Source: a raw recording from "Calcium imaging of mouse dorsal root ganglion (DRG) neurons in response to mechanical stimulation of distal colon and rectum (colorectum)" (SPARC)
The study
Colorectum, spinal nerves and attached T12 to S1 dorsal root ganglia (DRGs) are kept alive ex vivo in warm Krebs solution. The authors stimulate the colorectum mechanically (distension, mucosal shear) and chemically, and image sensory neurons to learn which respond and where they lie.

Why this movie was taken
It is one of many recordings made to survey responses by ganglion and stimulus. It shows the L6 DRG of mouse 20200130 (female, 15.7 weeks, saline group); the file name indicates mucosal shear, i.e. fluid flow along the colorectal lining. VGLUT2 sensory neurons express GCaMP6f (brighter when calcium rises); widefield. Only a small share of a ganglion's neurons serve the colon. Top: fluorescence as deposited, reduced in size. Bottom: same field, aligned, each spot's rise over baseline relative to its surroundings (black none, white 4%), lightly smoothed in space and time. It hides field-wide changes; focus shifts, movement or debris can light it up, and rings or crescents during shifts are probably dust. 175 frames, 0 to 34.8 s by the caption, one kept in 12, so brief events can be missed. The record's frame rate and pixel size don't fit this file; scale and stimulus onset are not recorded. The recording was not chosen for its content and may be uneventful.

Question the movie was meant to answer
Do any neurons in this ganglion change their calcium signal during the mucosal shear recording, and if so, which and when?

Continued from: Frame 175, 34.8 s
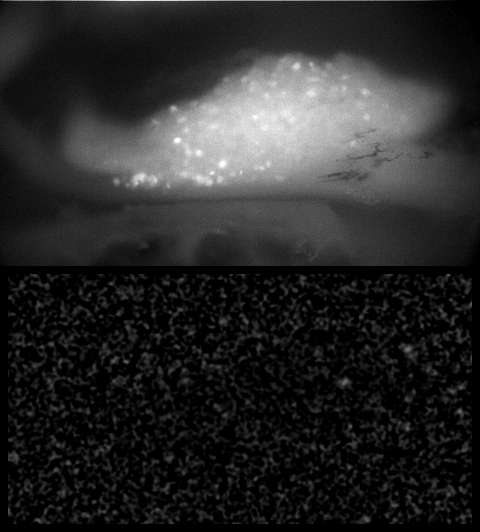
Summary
The L6 DRG houses sensory neurons that relay peripheral input to the spinal cord. Shear should depolarise mechanosensitive colorectal endings, and spikes invading the soma would admit calcium and brighten GCaMP6f. The conspicuous VGLUT2 somata stay within about 2% of their surroundings, but about eight dimmer, soma-sized sites give repeated transients of about 4 to 8%. These rise within about 0.2 to 0.4 s, fall more slowly and keep their place. The interior cell is raised at 0 to 1.6 s, 6.4 to 7.4 s and 8.6 to 13.8 s, with brief bursts near 18.2, 20.8 and 24.4 s. The right-of-centre cell is silent until 14.2 s, then fires in bursts, most strongly from 24.2 to 32.8 s. Four neighbouring upper-edge cells fire in turn, which can look like one signal splitting or moving. A spot farther right and one on the right upper edge fire intermittently. Broad patches in the tapering right end, and a few weaker spots, are less certain. A faint shade crosses the left half at 23.0 to 24.0 s, and the field makes tiny steps at 6.2 and 28.2 s; neither explains the transients.

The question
Yes: a few neurons very probably change their calcium signal, at the sites and times above. Most of these sites are also active in other recordings of this ganglion near this focal depth, one during shear and two during probable distension. They are not raised above noise at the same camera positions when the ganglion lies elsewhere in the field, so faulty sensor pixels are unlikely. Whether shear drives them is not answered. Some are active at 0.0 s, bursts continue to the end, there is no ganglion-wide onset, and no stimulus time is recorded. Activity during both stimuli suggests ongoing firing, though a muscular-mucosal afferent would also respond to both (PMC6513768). The late start of the right-of-centre cell (14.2 s; see 16.6 and 26.2 s) would be the first thing to compare with the shear onset. Brief or weak responses and field-wide changes could have been missed.

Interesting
1. The active cells are dim at rest and the bright ones are unresponsive. Active neurons may have low resting calcium or lie deeper, while bright somata may hold more indicator or be damaged. The pattern is clear, its cause a guess. A nuclear or red reference label and potassium depolarisation at the end would show which cells can respond.

2. Firing seems to be ongoing. In the L4 DRG of control mice in vivo, about 10% of neurons were classed as spontaneously active (PMC11017743). Confidence is moderate. Recording before any stimulus, then blocking the nerve with lidocaine between colon and ganglion, would separate firing that arrives from the periphery from firing that starts in the ganglion.

3. Dark, branching structures persist over the ganglion's lower right part. They could be pigment cells in its covering or blood-filled small vessels, and may hide neurons beneath. Their presence is clear, their identity uncertain. Brightfield imaging, vessel labelling and melanocyte staining would distinguish them.

